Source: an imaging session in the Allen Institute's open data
# A glance changes which somatostatin cells answer a picture

Somatostatin (Sst) interneurons are often described as the cells that sum activity over a broad patch of visual cortex and return inhibition in proportion. A cell like that should hardly care whether a large picture falls a few degrees to the left or right. The eight Sst-labelled cells recorded here, in one mouse's primary visual cortex, cared a great deal. One flick of the eye could silence one cell and recruit another while the screen kept flashing the same picture. Eye position told as much about their responses as running did, and running nearly tripled them.

The mouse was a surprise too. It had been trained to lick for water when the picture changed, and on this day it almost never did so in time. Yet all hour it kept braking on its wheel at the changes. These cells were therefore working in an animal that still reacted to the changes but had stopped reporting them.

## The cells and the experiment

Other work shows that Sst cells in the upper cortical layers are excited by surrounding pyramidal cells and inhibit those cells' dendrites. They also exchange inhibition with a second class of interneuron, the VIP cells. Their wide pooling has been proposed to explain why large stimuli suppress pyramidal responses (Adesnik et al., 2012), although some Sst cells are themselves tuned for size when a stimulus is well centred (Dipoppa et al., 2018).

This session comes from the Allen Institute's Visual Behavior project. The cells lay 275 µm deep, probably in lower layer 2/3, in a head-fixed five-month-old male. They carried the calcium indicator GCaMP6f and were imaged 31 times a second. For an hour, one of eight natural pictures flashed for 250 ms every 750 ms, typically twelve times before another took its place. The mouse knew these pictures from 45 earlier sessions. One thing was new: for the first time in its training, occasional flashes were left out. Five minutes of grey screen came before and after the task, and a short film closed the session.

A response here is the rise in a cell's fluorescence after a flash, with the surrounding glow subtracted, as a percentage of its resting signal. That signal includes much background, so the percentages understate the true changes, most of all in dim cells. All eight cells responded to pictures. Five preferred the same one overall and the other three shared a second, so together they were far from even-handed. Their mean response differed about sevenfold between the best and the worst picture.

Three cells recur below. The broad cell answered all eight pictures. The sparse cell answered only one. The slow cell was the last to rise after its preferred picture appeared.

## A few degrees of gaze select the responding cells

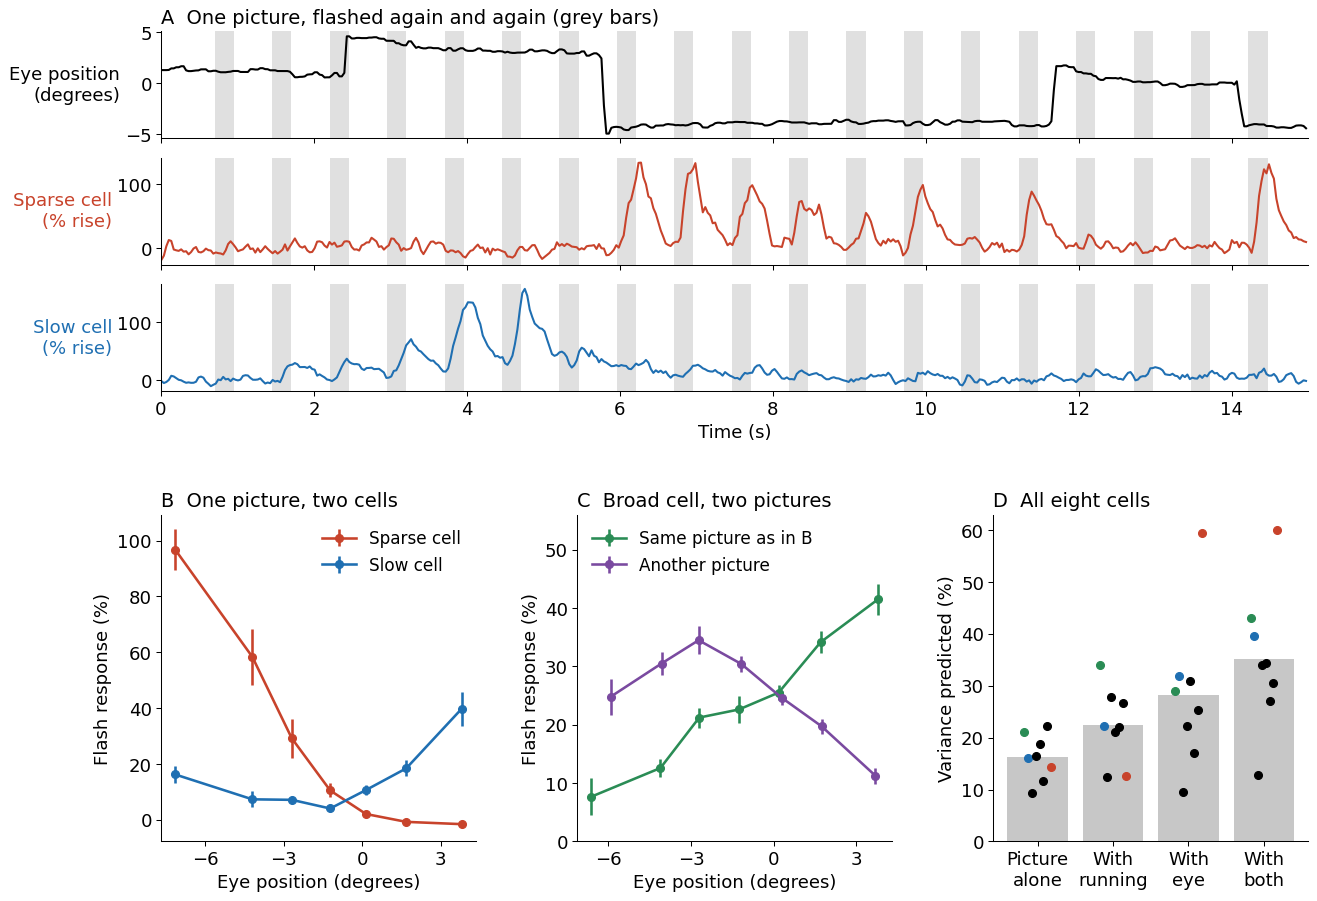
The eye held still for seconds at a time and then jumped, mostly horizontally. It made 690 such saccades during the task, with a median size of about 6 degrees, and spent nine-tenths of the time within a span of about 9 degrees. These angles rest on an assumed camera scale and eye size and are approximate.

That small range was decisive for the sparse cell. With the eye more than 3 degrees to one side of its usual position, the cell answered its picture strongly (a rise above 30%) on 93 of 123 flashes. With the eye on the other side of centre, it did so on 1 of 276. The slow cell preferred the same picture but the opposite gaze. Its response grew from 6% just short of centre to 35% on the side where the sparse cell was silent. Panel A shows a selected stretch in which the two take turns. When the eye crossed to the slow cell's side between two flashes, as it did 19 times, the sparse cell's response fell from 81% to nothing and the slow cell's rose from 13% to 30%.

Gaze could even reverse a cell's preference. With the eye to one side, the broad cell gave 32% to one picture and 16% to another. With the eye to the other side, the same two pictures gave about 13% and 40%. In four of the eight cells, the same shift of gaze clearly raised the response to one picture and lowered it to another.

Across cells, picture identity alone predicted 16% of the flash-to-flash variance in held-out trials. Adding running raised this to 22%, adding eye position raised it to 28%, and both together reached 35%. Without the extreme sparse cell, running and eye position tied at 24%. In seven cells, eye position still improved the prediction after running, pupil size, brain movement and elapsed time were accounted for. Eye records shifted in time gave no comparable improvement.

The likely mechanism is simply that moving the eye slides different parts of the picture across each cell's receptive field. A general signal about eye position, or a movement artefact, should push responses to all pictures in the same direction, and it did not. The inputs to these cells therefore seem to keep spatial detail on the scale of a few degrees. They could still come from a wide area, since receptive fields were not mapped. But part of what looks like unreliable activity here is an orderly response to a changed retinal image.

## Running amplifies the visual response and does little alone

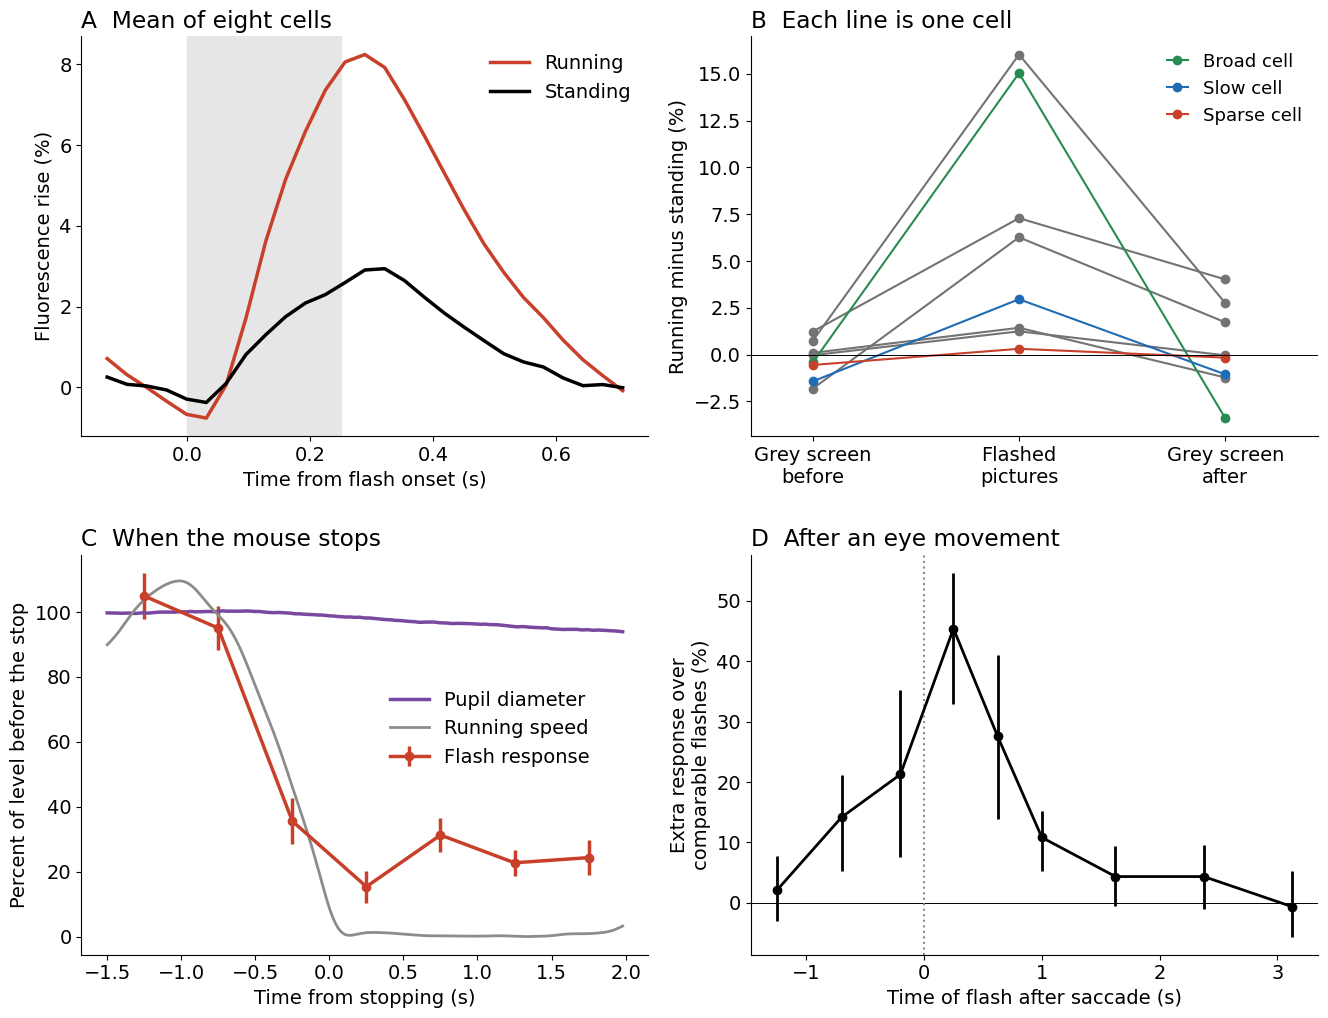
The mouse ran during 58% of flashes and stood during 29%, switching often. The mean response was 2.8 times larger during running (95% interval 2.4 to 3.1). Seven cells showed the gain plainly, by factors of 1.7 to 4.5. In the sparse cell gaze masked it, but at matched eye positions that cell too responded 1.9 times more strongly. The gain began with the first slow steps. The mean response was 2.4% at rest, 4.1% at 1 to 5 cm/s, 6.6% at 10 to 20 cm/s and 7.8% above 30 cm/s. The gain was just as large when the brain was moving least.

Running needed a picture to act on. During the task it raised mean fluorescence by 6.3 percentage points. In the two grey periods the differences were −0.3 and +0.4 points. One cell was a clear exception, becoming active at most running starts on the grey screen. A second also brightened, but in step with the shifting of the brain, so it was probably just moving into focus.

The gain followed the legs more closely than the pupil. Within a second of a stop, responses fell to a third or less of their former size. Over that second the pupil narrowed by only about 3%, against a usual difference of about 10% between running and standing. The pupil lags the brain's arousal signals by up to a second (Reimer et al., 2016), so a fast drop in arousal remains possible. In the standing mouse, however, responses were similar with a small, medium or large pupil, at 2.0%, 2.8% and 2.4%.

One influential model has running excite VIP cells, which then silence Sst cells. These cells did the opposite, as others have found during visual stimulation (Pakan et al., 2016). Dipoppa et al. (2018) also found that running excited most Sst cells on a grey screen, which was not the case here. The probable explanation of the gain is that running strengthens their visual drive, from nearby pyramidal cells or from further afield, and that these Sst cells stay near or below threshold without that drive.

## The flash after a saccade gets a further boost

Eye movements had a second effect, separate from where the eye landed. When a saccade fell in the half-second of grey before a flash, as it did 488 times, the response was 45% larger than to other flashes with the same picture, eye position and running speed (interval 33 to 55%). All eight cells leaned this way, by 16 to 96%, and the boost had mostly gone by the next flash (panel D above). On a plain grey screen, 130 saccades activated only the cell that also answered running starts, so the boost too depended largely on a picture.

A saccade might refresh the response by moving the picture onto unadapted inputs. The boost was indeed only about 25% when the picture had itself just changed and was already fresh, although 30 such occasions are too few to be sure of the difference. Two observations count against refreshment as the whole story. Gaze shifts of about 4 degrees gave a boost of 53%, no less than the 43% from shifts twice that size. And responses were already up by 14% on the flash before the eye moved.

Saccades were also tied to the body. Only 1% occurred without wheel movement within a second, and median speed rose from 5 to 12 cm/s across them. Closer allowance for running and pupil reduced the boost to 32%. Mouse visual cortex is known to receive a non-visual saccade signal from the pulvinar (Miura and Scanziani, 2022), which is one candidate. My guess is a brief rise in gain that accompanies the whole act of looking and setting off. This session cannot separate the eye's share from the body's.

## Some cells mark a change at once, and others a flash later

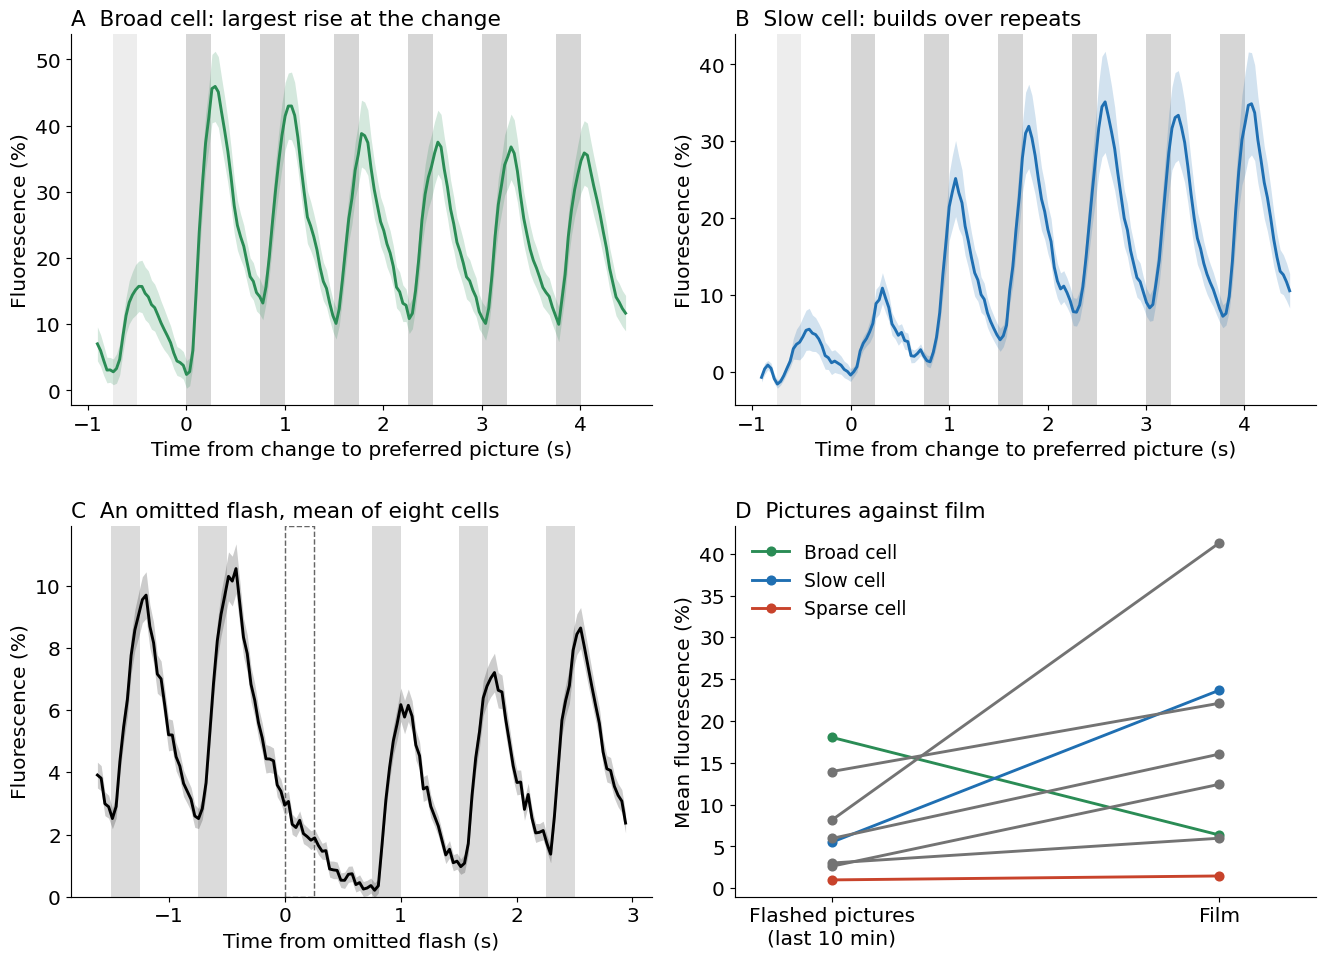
The first flash of a new picture evoked a mean response 41% larger than late repeats did, with picture, gaze and running taken into account. The excess was 39% on the second flash, 23% on the third and 14% on the fourth. Correcting for calcium left over from the previous flash lowered the first figure to 30%.

This gentle decline hides opposite behaviours. Three cells jumped at the change, by 53 to 95%, the broad cell among them. Three others showed no reliable excess until the second flash. The slow cell went further: its response was 38% below its late level at the change and 57% above it one flash later. For its preferred picture, its response climbed from 7% to 15% to 19% over the first three flashes. The balance among the cells thus shifts during the first two seconds of a new picture.

Cells also differed within a single flash. For their preferred pictures, seven reached half their peak 103 to 141 ms after onset, and the slow cell took 180 ms. These times include the indicator's lag. There was no fixed firing order, however. One cell reached half its peak in 71 ms for one picture and 141 ms for another, a gap about as large as the whole spread between cells. The picture apparently decides which inputs arrive first.

Both depressing and sensitizing Sst cells have been described with sustained high-contrast stimuli (Heintz et al., 2022). The cells that jump at a change probably inherit the adaptation of their pyramidal inputs. Pyramidal synapses onto Sst cells are known to strengthen with repeated use, which might explain both the slow cell's late rise and its build-up. That link is a guess based on one cell.

## A missing flash leaves a hole

The 212 omissions were the first this mouse had met, and they evoked no burst in the Sst population, even among the first ten. Mean fluorescence sank from a peak of 10% on the preceding flash to 0.3% by the end of the gap, essentially the grey-screen level. Only one cell kept appreciable activity through it. Forty-five sessions of a fixed rhythm had not left these cells firing on the beat without a picture.

The longer rest did not produce a rebound either. The returning picture lifted fluorescence only to 6%, and recovery took several flashes (panel C above). Much of that shortfall is just the missing calcium of the omitted flash. Depending on how this is counted, the mean new response was unchanged or 23% smaller. Two cells were weaker by either measure, the slow cell by about half and another by about a third.

VIP cells are known to ramp up during omissions of familiar pictures in this task (Garrett et al., 2020), so they may be holding Sst cells down when the picture returns. Synaptic facilitation fading during the gap would look much the same. The second idea has the merit of explaining why the slow cell is weak both after a gap and after a change.

## An hour of repetition did not wear the cells down

After thousands of flashes, responses were no smaller. During running, the mean rose from 5.4% in the first quarter of the hour to 7.8% in the last, while in the standing mouse it stayed near 2%. Six cells grew reliably once gaze and saccades were allowed for. The pupil widened by 17% over the same period, so a slow change of state is a possible cause. The growth itself is uncertain, because the focus evidently drifted: cells' resting brightness above background ended at 0.4 to 3 times its starting value. Responses grew in dimming as well as brightening cells, which makes drift an incomplete explanation.

The film showed how much capacity the task had left unused. Six cells were 1.6 to 5 times more active during it than in the last ten minutes of flashes (panel D above), although the mouse ran less. Seven cells followed its scenes reliably, with correlations of 0.54 to 0.75 between showings. The film was on screen continuously and the stills only a third of the time, which could account for much of the difference.

The broad cell went the other way. It was among the most active cells during the task, yet only a third as active during the film. It may prefer sudden onsets, or the film may simply have held little that suited it.

## The mouse braked at changes it did not report

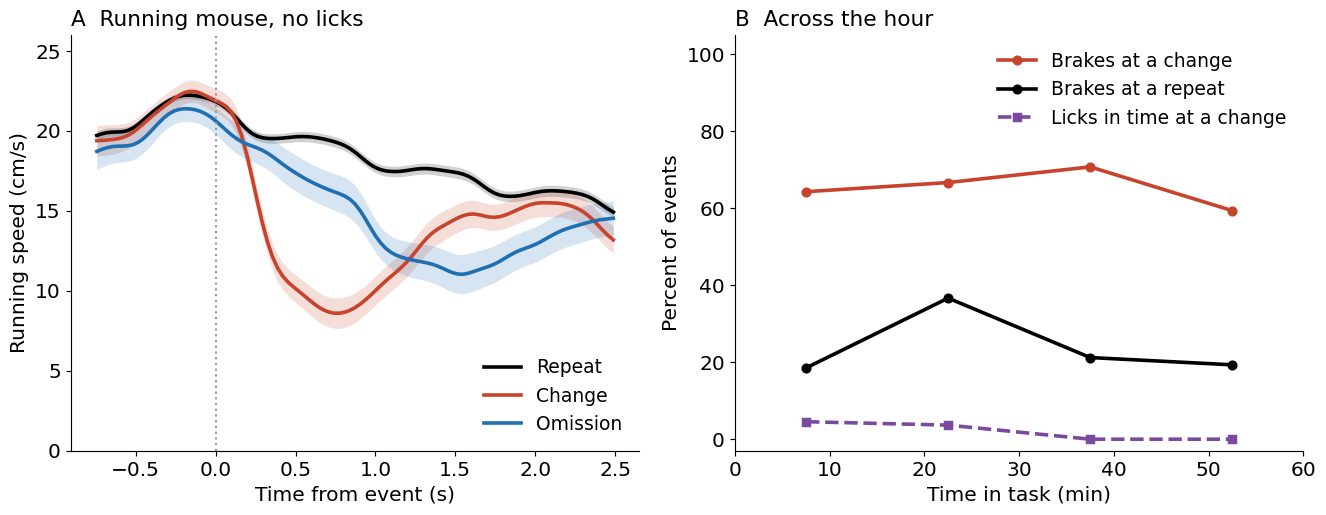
The mouse licked in time for only 6 of 311 scored changes and earned nothing after the 25th minute. It did lick about 460 times, mostly early in the hour and at the wrong moments. By the task's own measure it was hardly taking part.

Its legs show otherwise. On 125 changes it was running briskly and did not lick at all. Its speed fell from 22 to 9 cm/s within a second, compared with a drift to 19 cm/s after a repeat. It at least halved its speed on 66% of those changes and on 23% of repeats. Braking began about 200 ms after the new picture appeared. In the final quarter of an hour, long after the last reward, the figures were still 59% and 19%. Omissions slowed the mouse too, but mainly when the picture came back, at which point it braked 48% of the time.

Slowing after changes is known in mice that perform this task (Garrett et al., 2020). Here it survived without the lick. It could be a trained preparation to drink or an untrained reaction to something new. Either way it matters for the circuit. Because Sst responses collapse when running stops, a change can reach these cells twice, first through the eyes and then through the pause it provokes.

One further pattern is only a lead. The pictures that drove these cells most were the ones the mouse braked for least. It braked on 2 of 9 changes to the cells' best picture and on 17 of 19 changes to one of their weakest. Across the eight pictures the rank correlation was −0.79. Stronger Sst inhibition might make a change less noticeable, but some property of the pictures could produce both effects, and for a given picture the link was marginal.

## What the session adds up to

These cells report a picture as it falls on the retina at that moment. Gaze and picture together select which cells respond, movement sets how strongly, and the last few flashes shift the balance between early and late responders. If their output follows their calcium, dendritic inhibition in this patch of cortex is redistributed with each glance and falls away within a second of each stop.

That reading rests on eight cells in one mouse, with no pyramidal or VIP cells recorded and nothing manipulated. Silent Sst cells would have been missed. The mouse line also labels some cells of other types (Hu et al., 2013), and the small, dim sparse cell, with its extreme selectivity, could be one of them. The dependence on gaze holds in six of the other seven cells without it.

